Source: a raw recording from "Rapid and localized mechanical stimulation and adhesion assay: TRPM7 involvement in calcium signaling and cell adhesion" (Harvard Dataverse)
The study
The authors vibrate the soft gel beside human umbilical vein endothelial cells (HUVECs) with a glass probe and record intracellular calcium, comparing gel coatings in one series and TRPM7 siRNA with non-targeting siRNA in another.

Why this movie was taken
It is one of many single-field recordings, not selected for what it shows. It belongs to the coating series, in the full-fibronectin control condition (20 kPa polyacrylamide, Sulfo-SANPAH-activated; no siRNA; 37 °C). Left: DIC. Right: same field, YPet/ECFP ratio of the Cameleon calcium sensor (higher = more calcium), log colour scale: blue <=1.5, cyan 2.0, green 2.7, yellow 3.7, red >=5. Brightness follows sensor fluorescence; colour in dim areas is unreliable. 40x widefield, about 0.4 µm per pixel (inferred); no scale bar. 28 unevenly spaced frames over 678 s: frames 1-6 every 30 s (0-150 s), a pause, frames 7-15 every 6-8 s (236-288 s), then every 30 s. The stimulus (about 207 Hz, probe about 6 µm from the cell edge, then lifted) fell in the pause between frames 6 and 7; it is not filmed and the probe position is not logged. Fluorescence was smoothed, background-subtracted and channel-aligned; no bleach or drift correction.

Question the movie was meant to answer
Does the calcium ratio in the cell differ before and after the vibration, and if so where, when and for how long?

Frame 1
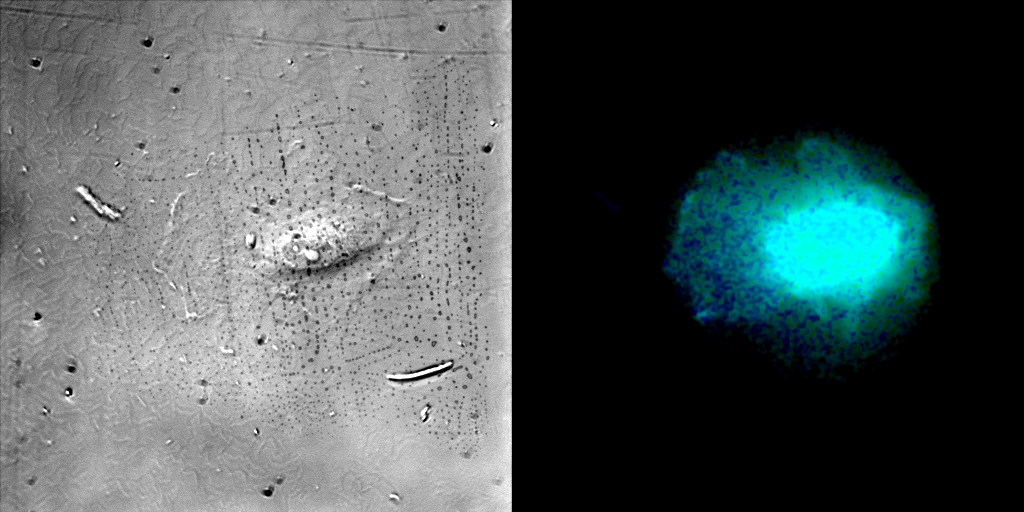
A single, isolated human endothelial cell is spread on a soft fibronectin-coated gel. Its integrins bind the fibronectin and couple the actin cytoskeleton to the gel, so gel movement should pull on the cell. In endothelial cells generally, pumps in the plasma membrane and ER hold cytosolic calcium near 100 nM against a roughly ten-thousand-fold gradient. Stretch can raise it by opening membrane channels (TRPM7 is the study's candidate) or by releasing ER stores through IP3 receptors. Cameleon reports this because calcium-bound calmodulin folds the sensor and increases energy transfer from ECFP to YPet. The experiment asks whether vibrating the gel beside the cell changes that ratio.

Before any stimulus, the cell appears to be at rest: the ratio is low and even, near 2, across the thick central region holding the nucleus, with no local hot spot or wave. The centre shines because it contains more sensor, not more calcium. The surrounding lamella is so thin that its mottled ratio is mostly noise, so small edge signals would be hard to trust. Along one margin, short ridges in DIC coincide with slightly brighter sensor, probably ruffles or folded edge. One frame cannot show whether calcium is steady or between spontaneous spikes; the remaining pre-stimulus frames test that.

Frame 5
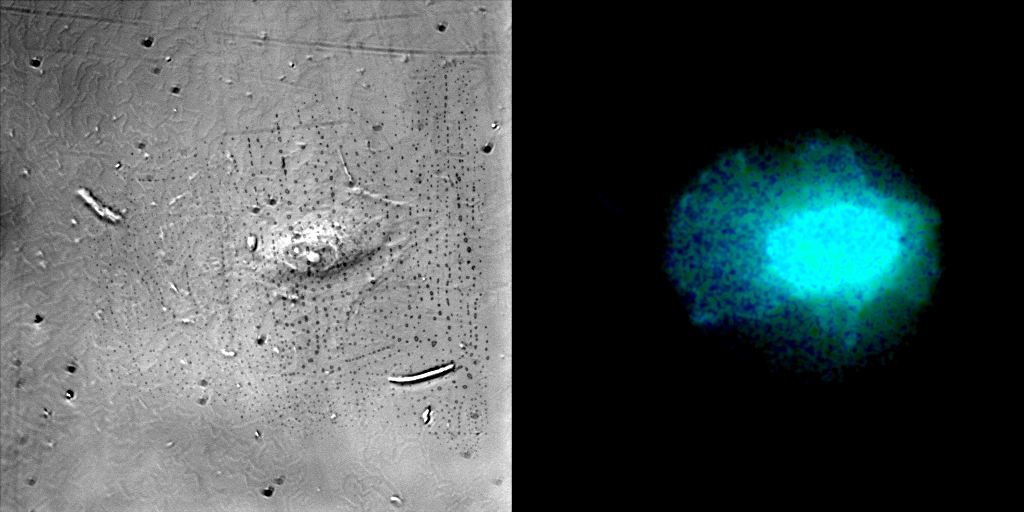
The cell holds its calcium at a resting level while its actin edge keeps remodelling. The ratio over the nucleus and surrounding thick cytoplasm stays near 2 in all five frames, which by the acquisition schedule span about two minutes. The central hue drifts very slightly toward lower ratio, which could be sensor bleaching as easily as a real fall. No wave or sustained rise appears, so influx and leak are probably balanced by pumping, though 30 s sampling could miss a brief spike.

The margin is not static. The long curved ridge along the broad lamella breaks up and mostly flattens, while a new ridge rises on another side, near a fold that persists. The new ridge also carries brighter sensor without a distinct ratio change, as expected where folded membrane stacks more cytoplasm. This turnover supports the earlier reading of ruffles, probably driven by Arp2/3-branched actin, and shows that edge brightness can change before any stimulus without a calcium signal.

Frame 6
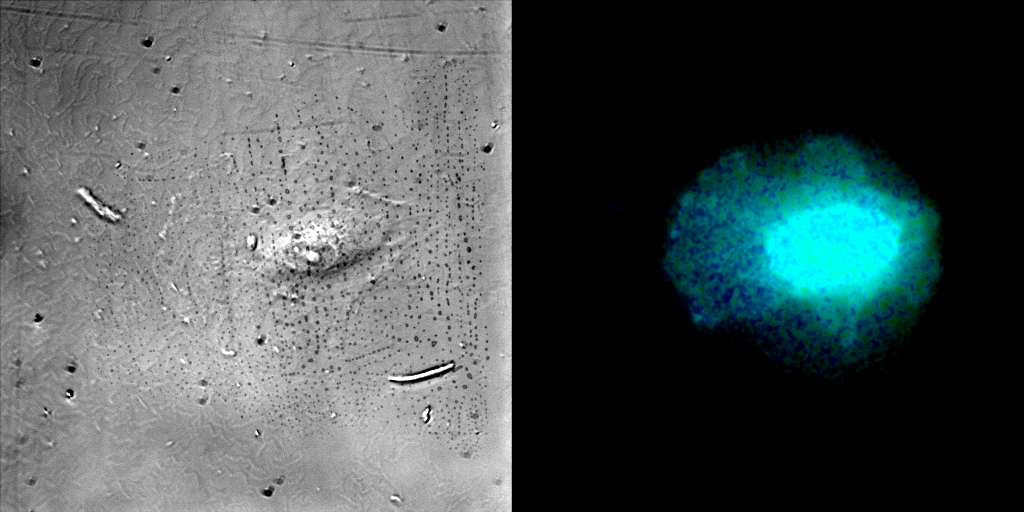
The cell reaches the end of its baseline with calcium still at rest. This is the sixth and last frame before the stimulus (150 s by the acquisition schedule), and the ratio over the nucleus and thick cytoplasm remains near 2, with no wave or hot spot. The slight downward drift has not clearly continued. Small hue differences across the dim lamella stay within its noise. Pumping therefore still appears to balance leak, and a sustained later rise would stand out against this baseline.

The edge keeps remodelling quickly. The ridge that had risen beside the persistent fold has flattened within one 30 s interval, and its streak of brighter sensor has gone with it, which strengthens the reading of a ruffle stacking cytoplasm. Meanwhile short new ridges rise on the broad lamella. This coming and going fits local actin assembly followed by collapse, probably under Rac control, and needs no visible change in whole-cell calcium.

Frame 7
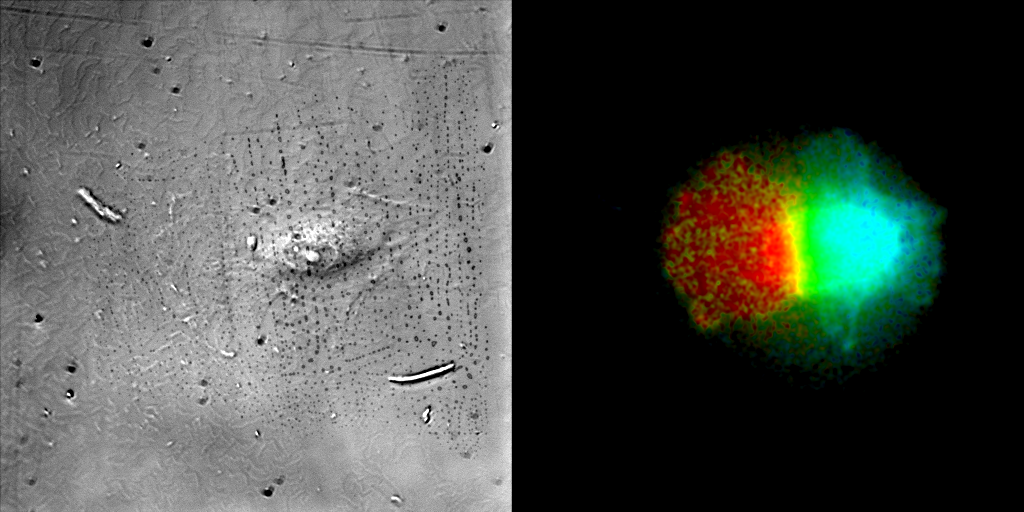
The cell has switched from rest to a strong, one-sided calcium signal. In this first frame after the unfilmed vibration (236 s by the acquisition schedule), the ratio is about 4.6-4.7 across the broad lamella and the near end of the thick cytoplasm, just below the scale top of 5 apart from noisy patches. It then falls to about 2.1 over roughly 15 µm, a steep boundary that reaches the probable nucleus. The far half is almost at rest. The change far exceeds the lamella's noise and reaches brightly labelled cytoplasm, so it is credible.

Fresh marks have appeared on the gel just beyond one corner of the broad lamella. They were probably left by the probe, which would place the stimulus on the side where calcium is high.

Calcium therefore probably entered through stretch-activated channels on that side, possibly amplified by IP3-receptor release. A small membrane tear or a spontaneous spike cannot be excluded. The steep edge could be a wave caught mid-crossing or a stationary boundary where pumps and buffers hold back local influx. The cell keeps its outline and attachment, so gross detachment is not the cause.

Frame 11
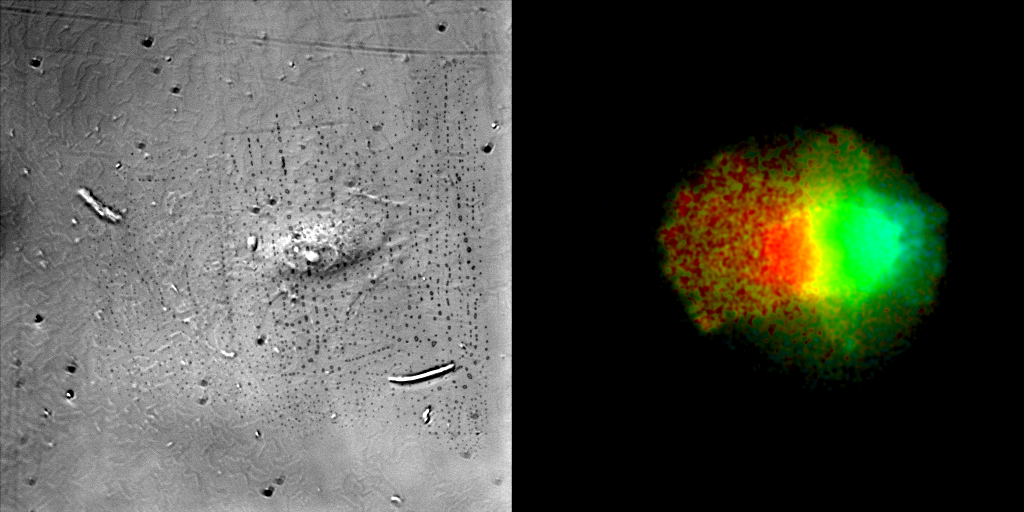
The cell takes up or releases a little more calcium, spreads it briefly, then begins to dissipate it. Within the first 6 s (236 to 242 s by the schedule) the near end of the thick cytoplasm rises from about 4.6 to the scale top of 5, and the boundary advances 8-10 µm, about 1.5 µm/s. It creeps only a few µm further, then stalls across the thick body over the probable nucleus. Mechanically triggered waves in chains of endothelial cells average about 17 µm/s (PMC3531288), so this is more like buffered diffusion, or a wave that failed, than a regenerative wave.

By 261 s the stimulated side has slipped to about 4.6 in the thick cytoplasm and 4.2 in the lamella, while the far half of the thick body has climbed from about 2.1 to 2.3-2.8, least at its far tip. The thin cytoplasm on the flanks rises sooner and higher, to about 3.2, perhaps because calcium passes round the thick body. The source has therefore probably slowed or stopped, with SERCA and plasma-membrane pumps clearing calcium.

In earlier work with a similar device, 80% of HUVECs responded globally, and depleting ER stores or blocking phospholipase C made most responses local (PMC3203865). This one-sided response suggests weak store amplification here. A large open tear looks less likely, though one that reseals remains possible.

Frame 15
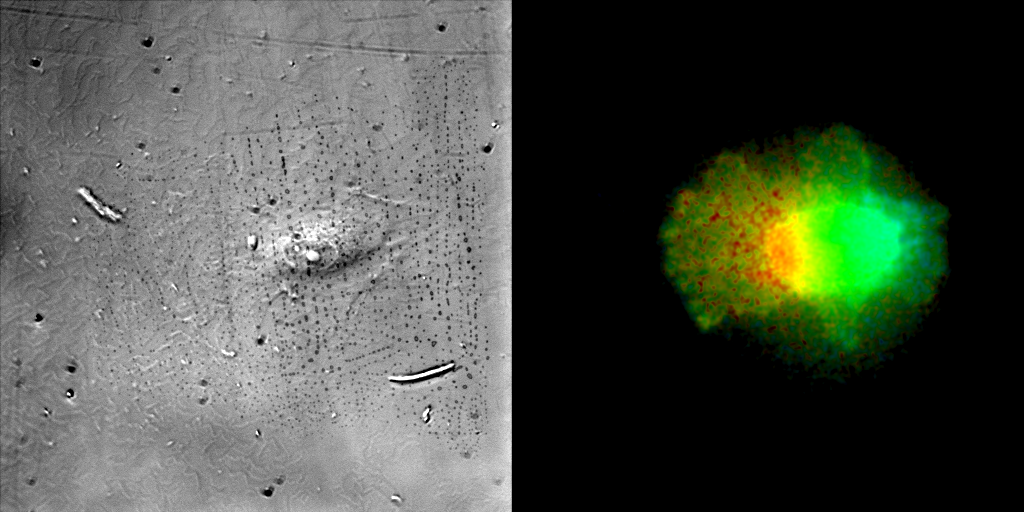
The cell is now clearing its calcium load, and the steep boundary is flattening from its high side. Over about 27 s of real time (261 to 288 s by the schedule), the thick cytoplasm on the stimulated side falls gradually from about 4.6 to 4. The upper part of the slope draws back 7-9 µm toward that side, while its foot stays in place. The far half stays near 2.4-2.7, with its end creeping up slightly. Bleaching alone would not lower one side while sparing the other, so this is probably pumping plus slow diffusion.

The outer lamella also falls, from about 4.2 to 3.6, and its outermost few µm reach about 3, lower than the thick cytoplasm beside it. The signal there is dim, but the fall is graded from the edge inward, whereas continuing influx at the edge should leave the edge highest. Entry has therefore probably ended or become small, and the thin lamella, with much membrane per volume, may export calcium faster. Small brighter-sensor folds stand out along the stimulated margin, possibly renewed ruffling; the overall outline holds.

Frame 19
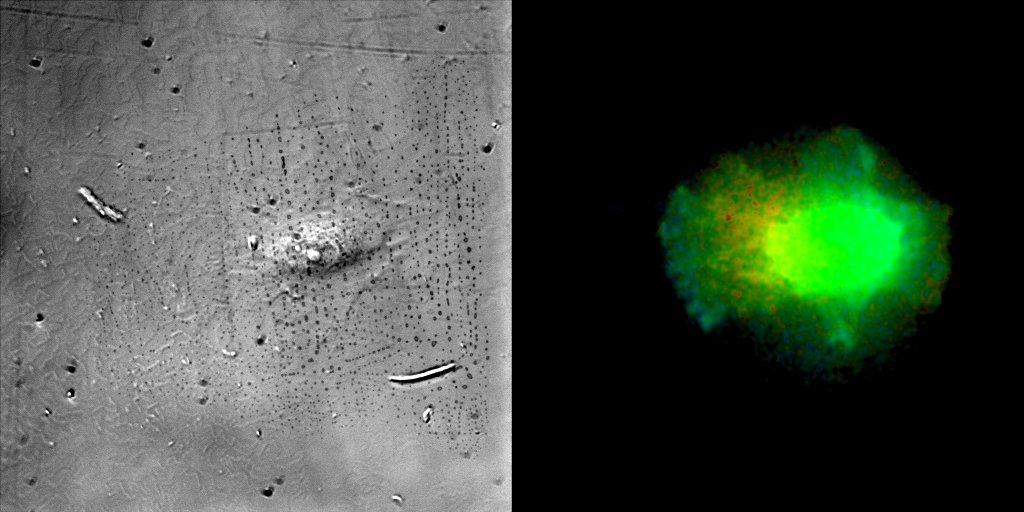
The cell is recovering from the edge inward while the remaining calcium evens out across its body. Over about 120 s of real time (288 to 408 s by the schedule), the thick cytoplasm on the stimulated side falls almost steadily from about 4 to 3.2, with no slowing yet. The steep boundary has relaxed into a shallow slope, and the difference between the two ends of the thick body has more than halved.

The far end still gains, from about 2.4 to 2.55-2.6 by 348-378 s, then levels off. That delayed rise probably reflects diffusion slowed by buffers, although weak store release or store-operated entry could contribute.

The outermost few µm of the stimulated margin, including its brighter folds, drop from about 3 to 2.4, while the inner lamella remains at 3.1-3.3. This strengthens the case that entry at the edge has ended and that plasma-membrane pumps clear thin cytoplasm fastest, though dim signal makes these values approximate. The cell remains above rest. Its outline largely holds, but part of the stimulated lamella's margin starts to draw back by 1-2 µm.

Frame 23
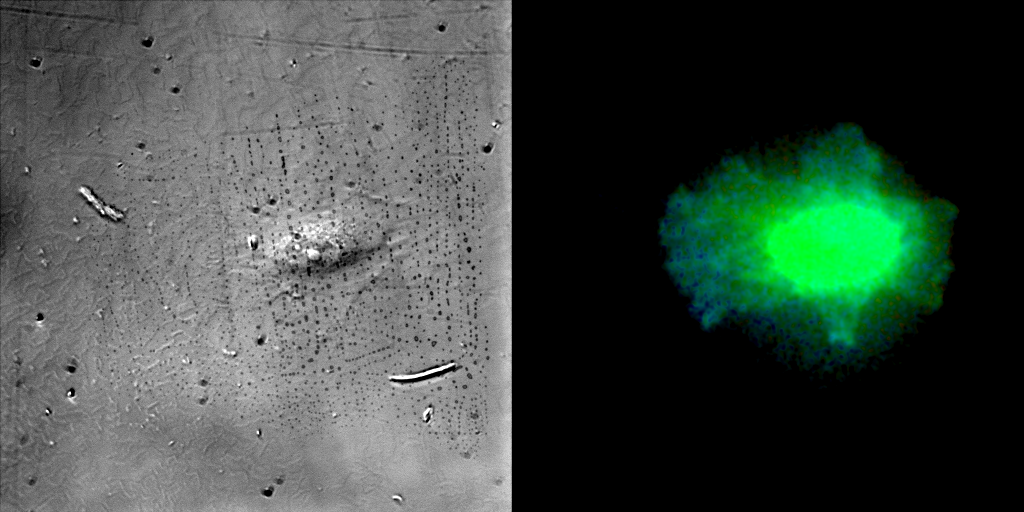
The cell has nearly finished evening out its calcium load, and its two sides now match closely. Over about 120 s of real time (408 to 528 s by the schedule), the thick cytoplasm on the stimulated side falls from about 3.2 to 2.6, fastest early, leaving only a faint slope across the body.

The far half has stopped gaining and slips back slightly, to about 2.45. A late plateau that turns over as the gradient disappears supports diffusion from the stimulated side as its source, and makes substantial ongoing store-operated entry less likely.

The inner lamella on the stimulated side drops from 3.1-3.3 to 2.4-2.5, and the outermost lamella to about 2.05, so calcium now falls from the cell body toward that edge, though the dim signal limits precision. Plasma-membrane pumps probably drain the thin cytoplasm first, while the thicker, buffered centre remains about a fifth to a quarter above its resting ratio near 2.

The cell stays attached, but part of the stimulated lamella's margin has drawn back a further 1-2 µm and most ridges have flattened, so edge remodelling continues during recovery.

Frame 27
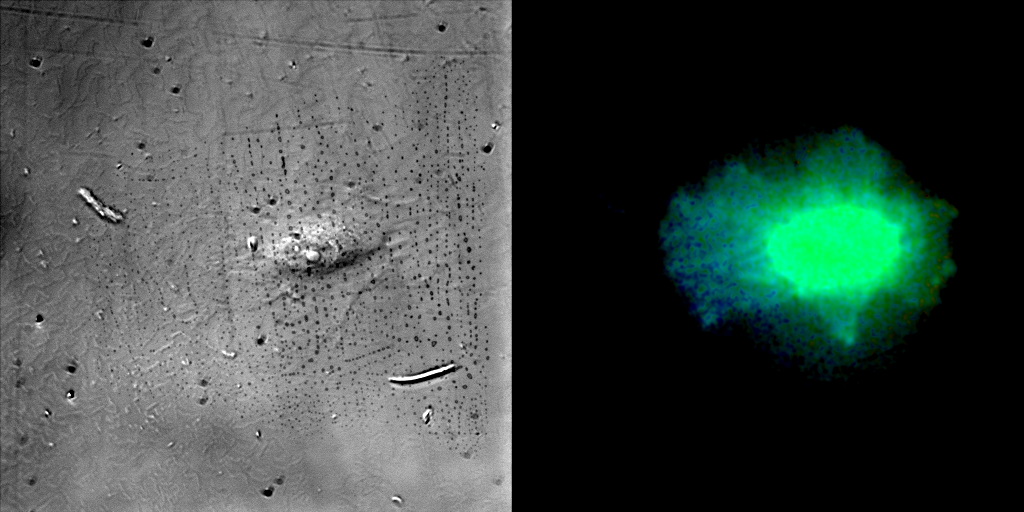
The cell is in the slow tail of its recovery and the one-sided calcium pattern has disappeared. Over about 120 s of real time (528 to 648 s by the schedule), the thick cytoplasm on the stimulated side falls from about 2.6 to 2.3, while the far half slips from about 2.45 to 2.37. The two sides match by 558 s, and the stimulated end finishes marginally the lower. A small rebound near 588 s affects mainly the lamella and coincides with brighter sensor overall, so it is probably measurement flicker, not a new calcium spike.

The fall is now much slower than just after the stimulus, probably because pump activity weakens as calcium nears rest. The centre still sits about 15% above its baseline. In other cells of this dataset whose thick body responded little or only briefly, the ratio ended within about 2% of its starting value, so sensor drift alone is an unlikely cause; slow release from buffers or a small residual leak fits better. The thin lamella reads about 1.9-2.1, close to its own resting value.

The fold near the lower cell body narrows at its tip from about 10 to 5 µm, so edge remodelling continues in an attached cell.

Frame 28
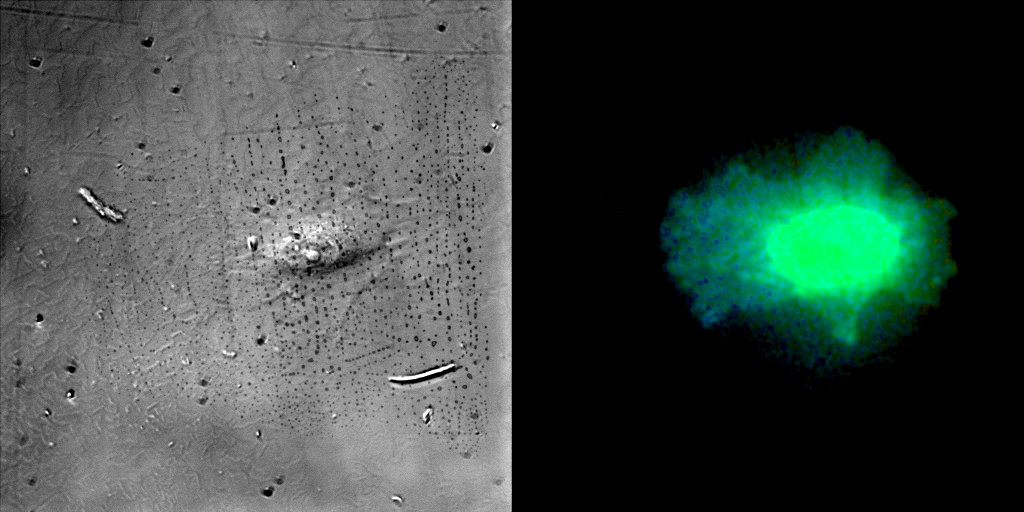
The cell ends the recording close to rest but not back at it. Over this last 30 s step (648 to 678 s by the schedule), the ratio in the thick cytoplasm stays near 2.33-2.39, with no remaining excess on the stimulated side. The broad lamella shifts up very slightly, but by no more than the earlier flicker, so this is not renewed entry. Pumping and leak have probably almost rebalanced, leaving a small residual elevation of about 15% in the cell body.

The fold's tip stays narrow, so its reshaping has lasted for at least two minutes in an attached, still-active margin.

For the study's question, this cell's ratio does differ after vibration: it is strongly raised on one side in the first post-stimulus frame, peaks there within about 12 s, spreads weakly, then decays over about seven minutes. The difference between the two sides halves in about 90 s and is gone by 558 s. Local influx followed by diffusion and pumping fits best, but the movie cannot identify the channel or exclude a tear that quickly resealed.

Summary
This endothelial cell holds cytosolic calcium low by balancing leak against pumping, and its integrins couple it to the fibronectin gel. During baseline (0-150 s by the acquisition schedule) the ratio stays near 2 while ruffles come and go.

At 236 s, the first frame after the unfilmed vibration, the ratio is about 4.6-4.7 in the broad lamella and adjoining thick cytoplasm, while the far half is almost at rest. By 242 s the near thick cytoplasm reaches the scale top of 5 and the boundary has advanced 8-10 µm; it then creeps a few µm and stalls over the probable nucleus. By 288 s the stimulated side has fallen to about 4. The far end rises late, to about 2.6 near 378 s, then slips back. The two sides match by 558 s, and at 678 s the thick cytoplasm reads 2.33-2.39, about 15% above baseline.

Brief local entry, slow buffered diffusion and pump-driven clearance fit best. In earlier work with a similar device most HUVECs responded globally, and blocking ER release made most responses local (PMC3203865), so store amplification was probably weak here. The movie cannot identify the channel, separate influx from store release, or exclude a resealed tear.

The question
Yes, the ratio differs, but the movie answers only partly. The comparison between frame 6 (150 s; label 126 s) and frame 7 (236 s; label 151 s) is clear: near 2 everywhere, then about 4.6 on one side. Frames 8-9 hold the recorded peak. Frames 10-15 show the early decay of the steep gradient. Frames 16-24 show it flattening and disappearing; the side-to-side difference halves in about 90 s. A small elevation persists to 678 s. Other cells whose body responded little or briefly drift by only about 2%, so it is probably real, and full recovery is unproven.

Onset and delay are hidden by the 86 s gap, and the true peak by saturation. The probe position is unlogged, but fresh gel marks beside the corner of the responding lamella probably show where it stood. One cell without a sham control cannot prove that vibration caused the rise: another cell on the same coating shows a whole-cell spike before its stimulus.

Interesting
1. Calcium stays one-sided for minutes within one cell. Strong buffering (including by the sensor), crowded organelles around the nucleus, or continuing weak influx could explain it. The thin flanks fill before the far thick body, which fits a thick or heavily buffered centre slowing the spread. The persistence is clear, its cause uncertain. Test: uncage calcium on one side without vibration, at different sensor levels, and fit diffusion.

2. The thin lamella, initially near the scale top, falls below the thick cytoplasm, visibly at its edge by 288 s and throughout by about 528 s. High membrane area per volume could let plasma-membrane pumps drain it first. Moderate confidence, because its signal is dim, but a globally responding cell on the same coating also clears its thin edge first. Test: inhibit PMCA or SERCA separately and compare decay by region, using a brighter sensor.

3. The margin away from the stimulated lamella advances 5-8 µm and becomes more lobed, while part of the stimulated lamella's margin draws back 4-5 µm after about 288 s, and most DIC ridges have flattened by 528 s. This could mean repolarisation away from the stimulus, or only normal edge turnover. Low confidence in a calcium link: the advance began before the stimulus, and changing sensor brightness affects the apparent edge, though the retreat occurs where the sensor is not dimmer than at baseline. Test: membrane and actin markers, sham stimulation and BAPTA-loaded cells.

